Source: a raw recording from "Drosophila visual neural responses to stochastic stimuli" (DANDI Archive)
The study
The authors altered ion channel expression in single neuron types of the fly's motion-detection circuit, to ask how the timing of excitatory and inhibitory inputs sets the speed tuning of the direction-selective T4 and T5 cells.

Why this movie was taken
It is one of many recordings of Mi4, an inhibitory medulla input to T4, in control flies and in flies with RNAi against the calcium channel cacophony in Mi4. This is a living control female (Mi4_GC6f, no manipulation listed). Two-photon imaging of the optic lobe (930 nm excitation) shows GCaMP6f in Mi4, brighter when calcium rises. One fluorescence panel, scale not recorded; no structures are labelled. The session used visual stimuli, but what was shown during this clip, and when, is not stored. The clip is an excerpt (raw frames 4629-5408 of 11369), 4 raw frames averaged per movie frame: 195 frames, 0-59.69 s, about 0.31 s apart, assuming 13 Hz (a series header says 3 Hz, taken as an error). Averaging hides faster changes. Fixed contrast, slight smoothing, 2x enlargement; frames appear already motion-corrected, so black margins or jumps may occur. Stripes or uniform flicker are probably stray stimulus light. The excerpt was not chosen for its content and may be uneventful.

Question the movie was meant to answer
Does calcium in Mi4 neurons of a control fly change during the visual-stimulus session, and if so where and with what time course?

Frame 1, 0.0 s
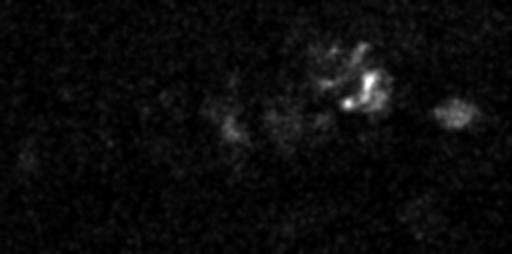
Mi4 cells are columnar medulla interneurons, roughly one per point in the fly's visual field. Known work shows that each receives ON-pathway input, partly from the lamina cell L5, and responds to brightening with a rather slow, sustained depolarization. Its GABAergic output in layer M10 inhibits T4 dendrites on one side of their receptive field, so the lag of that inhibition relative to the faster excitation from Mi1 and Tm3 helps set T4's direction and speed tuning. Calcium entering through voltage-gated channels, including cacophony, links Mi4's voltage to transmitter release and shapes its GCaMP6f signal. This control fly has its channels intact, so the recording tests how Mi4 calcium normally behaves.

At the start, GCaMP6f fluorescence is uneven among the sampled Mi4 profiles. One hooked neurite with a bulbous end is by far the brightest, thinner branches lie beside it, and a separate rounded profile, perhaps a cell body or an arbor cut in cross-section, is moderately bright; other patches barely exceed background. The bright neurite may hold more calcium, but higher indicator expression or better focus would look the same. One frame cannot separate resting signal from a response; only changes over time can.

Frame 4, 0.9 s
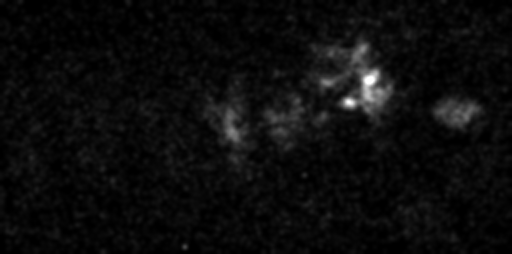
One Mi4 arbor may be gaining calcium at the end of this first second, while the brightest cells hold steady. The dim, elongated patch, the farthest from the rounded profile, keeps its level for the first three time points and is about 40% brighter at 0.9 s. The diffuse patch beside it gains about 30% in the same step, and the rounded profile and the bright branches barely change. Each Mi4 sees a different point in space, so an ON response could start in some columns and not in others, but one time point cannot yet tell a response from noise.

The hooked neurite is better read as two bright swellings with a dimmer link. Swellings like these could be synaptic varicosities, where calcium enters close to release sites. Their steady brightness fits either graded, sustained Mi4 signalling that keeps some channels open or plain baseline indicator fluorescence. The smaller swelling dips at 0.3 s and is bright again by 0.6 s, which is little more than its noise.

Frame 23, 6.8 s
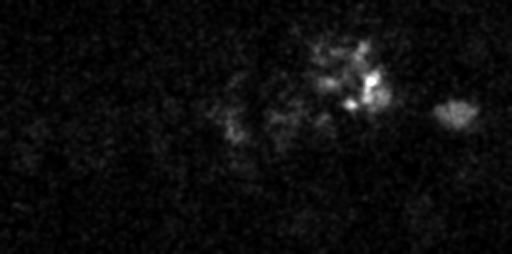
Two Mi4 arbors carry a signal that lasts seconds and then fades, while the bright cells change little. The elongated patch stays raised from 0.9 to about 3.4 s, then loses roughly a quarter of its brightness by 5-7 s. The diffuse patch next to it is raised until about 2.8 s and then drops by about a fifth. Their whole areas dim, with outlines kept, as expected if calcium channels close and pumps clear calcium throughout each arbor. A plateau of two to three seconds would suit the sustained ON response described for Mi4, but without the stimulus record it could also be spontaneous, and a small change in depth cannot be fully excluded.

The two swellings and the link between them keep their level, apart from brief flicker. The branches above them gain about 10%, and the rounded profile rises only slightly toward the end. GCaMP6f usually decays within about a second, so a strong response in these brighter cells should have stood out. Calcium therefore seems to change in some columns and not in others.

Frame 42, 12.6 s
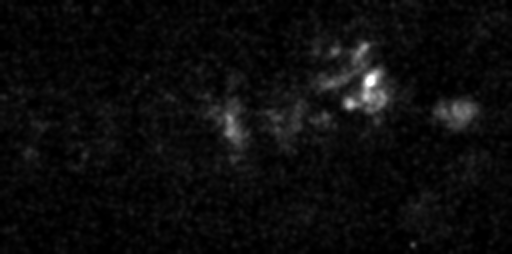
Calcium probably rises in one Mi4 column at the end of this interval. The elongated patch sinks to its faintest around 7.5-9.5 s, recovers partly by 11-12 s and then jumps, so that it averages about 1.7 times its 9.5-11.4 s level from 12.3 s, peaking at 12.6 s. The whole patch brightens in proportion and keeps its shape, as an arbor filling with calcium would, and the two swellings do not rise with it. Mi4 cells view different points in space, so a stimulus reaching one column, or spontaneous activity, could do this. At 12.6 s the branches beside the swellings look like one thin neurite, but photon noise alone redraws faint branches this much from one time point to the next, so this is weak evidence for a change in focus.

The earlier dip is harder to read. While the elongated patch is faint, the rounded profile and the haziest branches near it brighten, by roughly 10-25% around 8-9 s, and both are back down by 12.6 s. Opposite changes at the two ends of the field could be calcium moving in different cells, but a slight tilt or depth change of the tissue would look the same.

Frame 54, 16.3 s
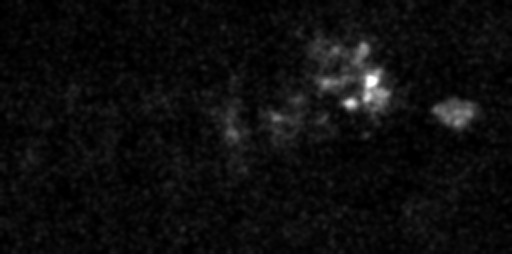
The elongated Mi4 arbor clears its signal within about a second. It is still bright at 12.9-13.2 s, close to its earlier level by 13.5 s and faintest around 15.1 s. A fall this fast is compatible with channels closing, pumps extruding calcium and GCaMP6f letting it go. The two swellings and the rounded profile stay within about 10% meanwhile, so the loss belongs to this arbor and not to the whole tissue. A second, shorter gain follows at 15.7-16.0 s and is gone by 16.3 s. It lasts only two time points, too brief for a sustained ON response unless the stimulus was equally brief.

The haziest branches above the swellings brighten by about a third over the same last three time points, while the swellings rise only slightly. That could be another Mi4 cell becoming active or a small shift in depth. No rise is common to all the cells.

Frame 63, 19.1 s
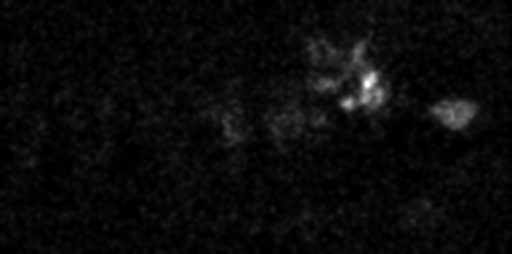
Most sampled Mi4 neurites dim together by the end of this interval. From about 17.5 s both swellings, the link, the branches and the two fainter patches all lose signal, and at 19.1 s they are lower than at 16.3 s by roughly 20% in the bright cluster and 30% in the faint patches. The rounded profile does not follow, so bleaching or a general loss of light is unlikely. Calcium could be easing down in several columns at once, for example if the light reaching them dropped and their depolarization relaxed. A change in depth would also dim thin neurites more than a thick body, and shared timing alone cannot separate the two.

The smaller swelling dips at 18.2 s, recovers at 18.5 s and falls again at 19.1 s. The last drop comes with the upper swelling and the link, so it is more than this swelling's private flicker and suggests that the bright cluster behaves as one unit, perhaps the arbor of one cell.

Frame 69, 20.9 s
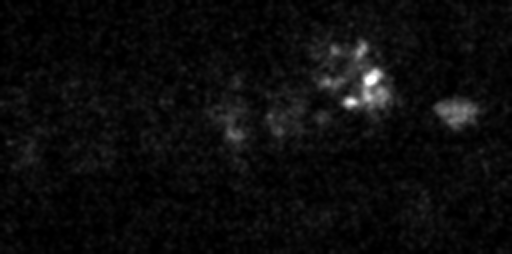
The Mi4 neurites that had dimmed together now recover together. Between 19.1-20.3 s and 20.9 s the two swellings, the link, the branches and both faint patches all regain roughly 10-30%, while the rounded profile stays level. The smaller swelling goes from one of its lowest values to one of its brightest. A modest depolarization reaching these neurites, reopening calcium channels in several columns, could produce this. It would be a small response, since the signal only returns to about its level before the dip.

Movement in depth would also carry thin neurites out and back together, and a thick body would show it least. The branches keep the same layout through the dip and recovery once noise is averaged over a few time points, which gives no direct sign of such movement. The change is therefore best described as a shared, shallow dip of about two to three seconds whose cause is not settled.

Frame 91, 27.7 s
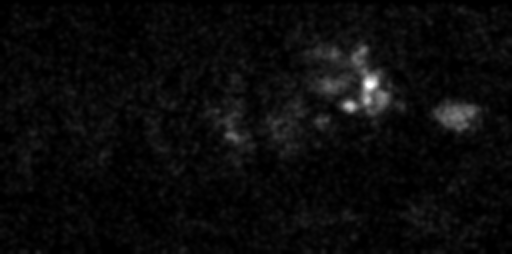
The diffuse Mi4 arbor, between the elongated patch and the swellings, shows the clearest change here. It brightens from about 21.5 s, is highest near 23.7 s at roughly 1.5 times its level during the preceding dip, and has fallen back by 26.5 s. Nearly the whole arbor gains signal, and its neighbours do not follow: the swellings slip by 5-10%, the rounded profile is steady, and the elongated patch peaks at other times, near 21.2 s and 24.6-25.5 s. A rise lasting four to five seconds in one column suits the slow, sustained signalling known for Mi4, with channels held open and then closing. A depth shift is a weaker explanation, because it should also affect the neighbours.

The smaller swelling holds its 20.9 s brightness until 22.2 s and is then about 10% lower, and the upper swelling drifts down similarly. Their shared course fits one cell whose calcium eases back to baseline. The change is small, and a slight common movement could equally produce it.

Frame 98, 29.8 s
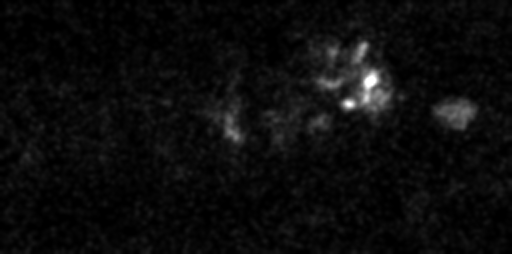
The elongated Mi4 arbor gains signal again and keeps it. It brightens from 28.0 s and averages about 30% above its 26.5-28 s level from 28.3 to 29.8 s, while the diffuse patch next to it ends slightly dimmer and the rounded profile stays level. Calcium probably rises in this column without the next one, as expected for cells that view different points in space. A rise held for nearly two seconds would fit a sustained Mi4 depolarization, though its trigger is unknown.

The tissue slides sideways slightly around 27.4-28.6 s and returns by 28.9 s, yet the arbor's brightness does not follow that movement, which weakens the idea that displacement drives it.

The smaller swelling rises by about 20% at 29.5-29.8 s, with a smaller gain in the upper swelling only in the last step. The link flickers between time points, within the noise of so small a region, so it says nothing about fast calcium switching.

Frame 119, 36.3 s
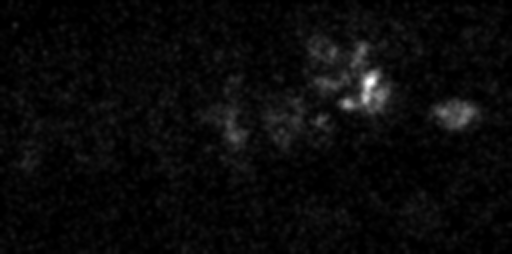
The sampled Mi4 neurites brighten together near 31-32 s, the nearest thing so far to a shared rise. The diffuse arbor leads from 30.8 s and reaches about 1.7 times its earlier level at 31.4 s. The elongated arbor is high through 31-33 s, the lobe beside the link peaks at 32.0 s, and the upper swelling and link gain about 10-20%. The rounded profile rises briefly near 32.3 s, while the smaller swelling was already bright. These arbors brighten over their whole extent with their layout kept, so a depolarization reaching several columns, and letting calcium in, is a fair reading. The lack of a stimulus record leaves its cause open.

The signal then comes down at different rates. The diffuse arbor is back by about 34 s, the elongated one stays raised until 36 s, and the bright cluster sinks slowly, so that both swellings and the branches are 15-25% below their peak by 35.7-36.3 s. Slow relaxation of a sustained response could do this. A gradual change in depth could add to it, although the different timing in each arbor is not what a simple shift would give.

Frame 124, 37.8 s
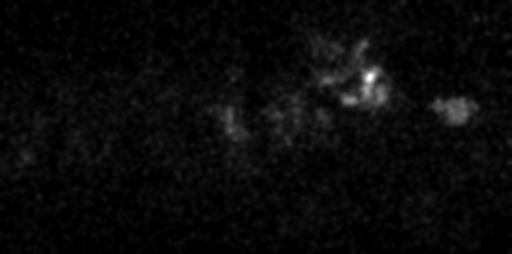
The bright Mi4 cluster keeps losing signal. The upper swelling and the branches decline through the interval to their lowest level yet at 37.8 s, the link and lobe stay well below their earlier level, and the elongated arbor, still bright at 36 s, drops by about a third by 37.2 s and then partly recovers. Calcium may be falling in several columns as an earlier depolarization relaxes, with fewer channels open and pumps removing the rest. The rounded profile changes little, which again means either that a different cell is unaffected or that a thick body is less sensitive to depth.

The smaller swelling follows the same low course apart from a short recovery at 37.2-37.5 s, and at 37.8 s it and the upper swelling dim together. The tissue also jumps sideways at that moment, so smearing by movement probably exaggerates the last drop. It does not explain the decline as a whole, which began before the jump.

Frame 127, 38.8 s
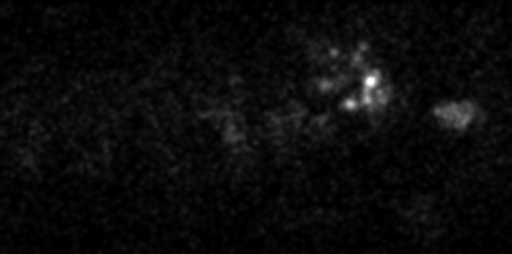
The bright Mi4 cluster stays at its low level. Both swellings recover from the dip at 37.8 s as soon as the tissue settles, by 38.2 s, but only to a plateau 15-20% below their brightness of a few seconds earlier, and the branches above them remain lower still. The abrupt part of that dip was therefore probably movement, while the slower loss beneath it persists. A lasting fall in several neurites would fit reduced calcium entry, for instance if these cells are less depolarized than before. A small, lasting offset in depth remains possible.

The elongated arbor dims again by 38.8 s and the diffuse arbor is also low, so the reduction is shared by neurites in different columns. The rounded profile holds its level. Outlines of the branches differ from one time point to the next only as much as photon noise allows, so they give no separate evidence of movement or of calcium.

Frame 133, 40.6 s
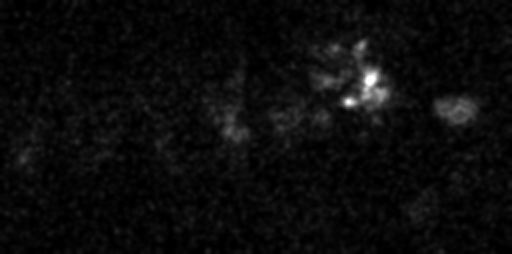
The bright Mi4 cluster recovers from its trough. From about 39.1 s both swellings, the link, the lobe beside it and the branches climb together, and by 40.6 s the swellings are about 20-25% brighter than at 38.8 s. The two swellings rise in step, which supports their belonging to one cell or one column. A slow depolarization reopening calcium channels would raise an arbor this gradually and fits Mi4's sustained signalling better than flicker does. A slow return in depth could also do it, though the cluster keeps its layout.

The elongated arbor joins late, brightening by about a third from 40.3 s. The diffuse arbor between them and the rounded profile do not rise, so the recovery is not common to every sampled profile.

The hint of a brighter rim on the rounded profile at 40.6 s is no more than noise in one time point. The profile is evenly filled when several are averaged, so whether it is a cell body is undecided.

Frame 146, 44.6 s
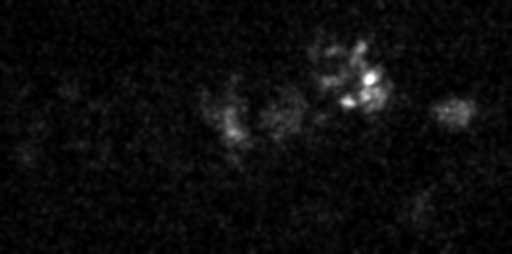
Calcium probably rises in one Mi4 column in the last second. The elongated arbor loses its previous small gain by 41.5 s, stays low until about 43.4 s and then climbs steadily, reaching about 1.8 times that level at 44.3-44.6 s. The whole arbor brightens in proportion with its outline kept, while the swellings, the diffuse arbor and the rounded profile stay within about 10% until the last time point, when the diffuse arbor gains a little. A depolarization confined to this column, opening its calcium channels for about a second, explains such a rise well. A change in depth confined to one arbor is less likely, though not excluded.

The branches seem to change from a streak to a ring to separate spots during the climb, but photon noise makes faint branches look this different between time points, and their total brightness barely changes.

The bright cluster meanwhile completes its recovery, with the branches above the swellings about a third brighter by 42.5-44 s than at 40.6 s and the swellings level.

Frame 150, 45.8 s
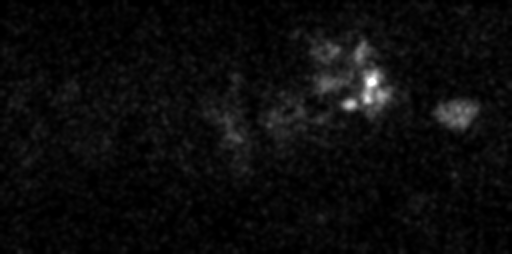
The elongated Mi4 arbor loses the signal it had just gained: about a third is gone by 44.9 s, and it is back to its earlier low level by 45.2 s. Channels closing, pumps extruding calcium and the decay of GCaMP6f can account for a fall over about half a second. The rise and fall together take only about two seconds, so if this was an ON response, it was to a brief stimulus; a sustained brightening should have held it longer. Spontaneous activity in this one column is equally possible.

The arbor fades as a whole with its shape kept, and the two swellings and the link hold their level. The diffuse arbor drops from a single brighter time point and recovers by 45.8 s, so it does not share the time course. The haziest branches above the swellings and the rounded profile end somewhat brighter, which leaves room for a small tilt of the tissue, but nothing else fades as this arbor does.

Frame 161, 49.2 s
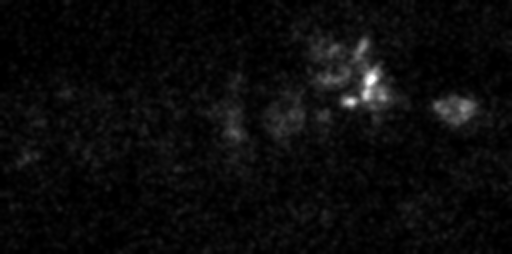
The Mi4 cells show no shared calcium rise over these three and a half seconds. The two swellings and the link hold a steady level, sagging by only about 5% toward 49 s, and the branches above them dim by roughly 15% from 48.0 s. That would fit calcium easing down slightly in the bright cluster, but it is close to the usual variation. The smaller swelling's changes from one time point to the next are within noise, as is the apparent bridge to the link at 46.5 s, so neither shows calcium moving along a neurite.

The elongated arbor is faint at 46.5-47.1 s, regains about a third by 47.4-47.7 s and drifts down again. This is far smaller than its rise at 44.6 s, and it could be a weak calcium signal in one column or noise around a low baseline. The rounded profile keeps its level, and its uneven rim at 49.2 s does not stand out from noise.

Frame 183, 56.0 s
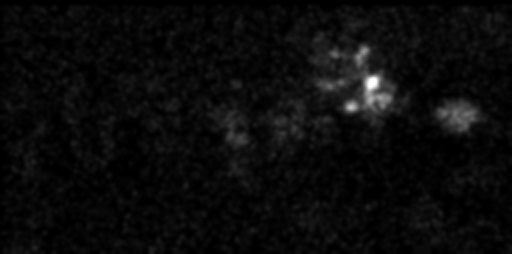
The bright Mi4 cluster gains signal for several seconds and then loses it. From about 50 s both swellings, the link, the lobe and the branches climb together, and over 52-55 s they are about 10-15% brighter than at 48-49 s, with the branches above the swellings up by some 30-40%. The smaller swelling is bright until 53.5 s and only slightly lower afterward, while the link stays high to 55.4 s. A modest, sustained depolarization of one cell or column, holding some calcium channels open for about five seconds, would look like this and suits Mi4's low-pass signalling. Drift in depth could also brighten a whole cluster, but its layout is unchanged.

The gain is not common to all cells: the elongated arbor falls to its lowest level so far, the diffuse arbor is flat or lower, and the rounded profile is steady. At 56.0 s the cluster dims abruptly as the tissue jumps sideways, so movement probably accounts for part of that last drop.

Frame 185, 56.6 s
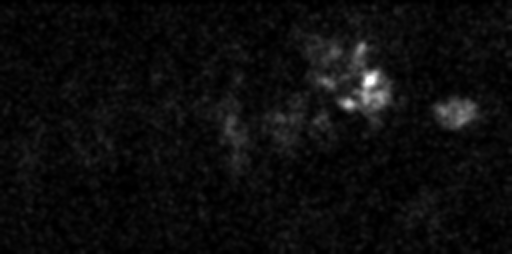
The bright Mi4 cluster stays below its level of a few seconds earlier. The tissue is still displaced at 56.3 s and nearly back by 56.6 s, yet the link and the upper swelling do not regain their earlier brightness. The smaller swelling recovers about 10% from its low at 56.0 s. The drop therefore was not only a jump sideways: calcium in this cell or column may have begun to fall as a sustained depolarization ended, or the jump left the cluster slightly deeper or shallower.

The elongated arbor remains faint and the diffuse arbor low, while the rounded profile is a little brighter, so no input common to all the cells is evident. The lobe and the elongated arbor seem to change shape, but no more than noise in single time points can explain.

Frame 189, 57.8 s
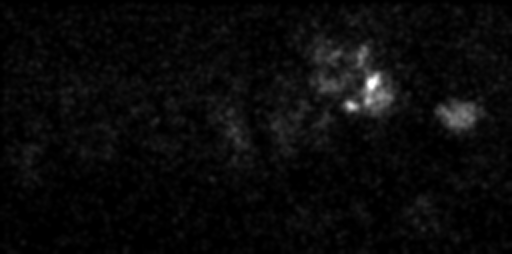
The Mi4 cells show no shared calcium rise. The bright cluster remains about 10% below its level at 52-55 s: the smaller swelling dips at 57.2 s and is only partly back at 57.8 s, the branches above the swellings stay dim, and the upper swelling is nearly steady. Persistence for more than a second after the displacement at 56.0 s is compatible with calcium having fallen in this cell or column. The tissue keeps sliding sideways in these time points, though, so movement could contribute.

The elongated arbor ends fainter than at 56.6 s, near its lowest level of the movie so far, and the diffuse arbor is also low. Both may simply be at rest, with little calcium entering. The rounded profile is slightly brighter than a few seconds earlier, unlike the neurites, so the loss is not bleaching. The brief stalk in the link does not correspond to a measurable gain there.

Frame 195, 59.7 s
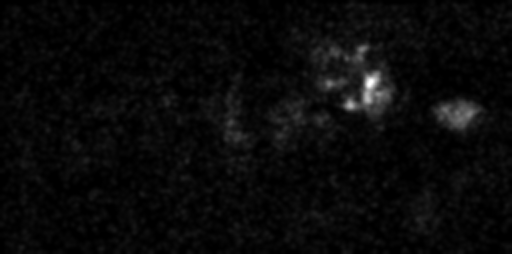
The bright Mi4 cluster ends the clip losing signal. After a brief high at 58.5 s, both swellings, the lobe and the branches fall together, and by 59.4-59.7 s they are 15-30% below that point, a dip like the one near 38 s. The elongated and diffuse arbors are also low, and the rounded profile is about as bright as at 57.8 s, so this is not general bleaching. Calcium may be falling in the cluster as fewer channels stay open, but the tissue is still shifting slightly and the clip stops before any recovery could be seen.

Over the whole minute, these control Mi4 neurites show no large response common to every cell, but their signal is not flat. Single arbors brighten one-and-a-half- to almost twofold for one to several seconds, and the bright cluster rises and sinks by 10-25% as a unit. These changes keep each arbor's layout, so calcium is the likelier cause for the brief rises confined to one arbor. For the slower, shared ones, movement in depth is still a rival. Without the stimulus record, none can be called a visual response.

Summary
Mi4 cells are columnar medulla neurons. Known work shows that they respond to brightening with slow, sustained signals and release GABA onto the base of T4 dendrites, where delayed inhibition helps set direction and speed tuning [PMC5435463, PMC7069908]. Over this minute no large rise and decay is common to every sampled Mi4 profile, but smaller changes lasting seconds are clear. The elongated arbor is raised at 0.9-3.4 s, near 12.6 s, from 28 to 36 s and at 44.0-44.6 s, the strongest about 1.6-1.8 times its surrounding level. The diffuse arbor peaks near 23.7 s and at 31.4 s. The two swellings, their link and branches change as a unit: a shallow dip near 19-20 s, a high near 31-32 s, a trough of 15-20% at 37-39 s, recovery by 41-43 s, a rise at 52-55 s and a fall at the end.

Calcium entry and clearance would explain why whole arbors brighten and fade with their layout kept. Movement in depth remains a rival, mainly for slow changes shared by thin neurites. The frame-to-frame redrawing of fine branches is no larger than photon noise, so it is not evidence of movement.

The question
Yes, in part. GCaMP6f signal changes locally, and in the bright cluster as a whole. The clearest time course is in the elongated arbor: it climbs from 43.4 s, peaks at 44.3-44.6 s and is back down by 45.2 s. Longer rises, of about four to five seconds in the diffuse arbor and about eight in the elongated one, fit Mi4's sustained signalling. Near 31-32 s most profiles brighten together. These changes are modest: in another control fly of the same dataset, Mi4 arbors rise about threefold for roughly ten seconds. I cannot link any change to a stimulus, because its timing and the receptive-field positions are unknown. Averaging hides brief events, and the indicator does not report voltage or GABA release directly.

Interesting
1. Mi4 profiles differ greatly in brightness throughout: the swellings outshine the elongated and diffuse arbors. They could be synaptic sites with higher resting calcium, but uneven expression, thickness or depth could look the same. I am sure of the difference, which is even underestimated because the upper swelling exceeds the display range. A calcium-independent red marker, presynaptic labelling and a depth stack would help.

2. The two swellings and the branch above them rise and fall together over seconds, while the rounded profile does not follow. The simplest reading is one cell, or one column, with shared calcium. My confidence is moderate in the shared course and low in its cause, because a depth shift would also act on all of them. Single-cell labelling with fast volumetric two-colour imaging could test this.

3. Neighbouring arbors have different time courses: the elongated one brightens alone near 12.6 and 44.6 s, and the diffuse one near 23.7 s. Single columns may be responding to their own points in space, or firing spontaneously. My confidence that these are calcium changes is moderate, because each arbor brightens as a whole and its neighbours stay level. Timed local flashes, darkness trials and depth tracking could show whether they follow light.

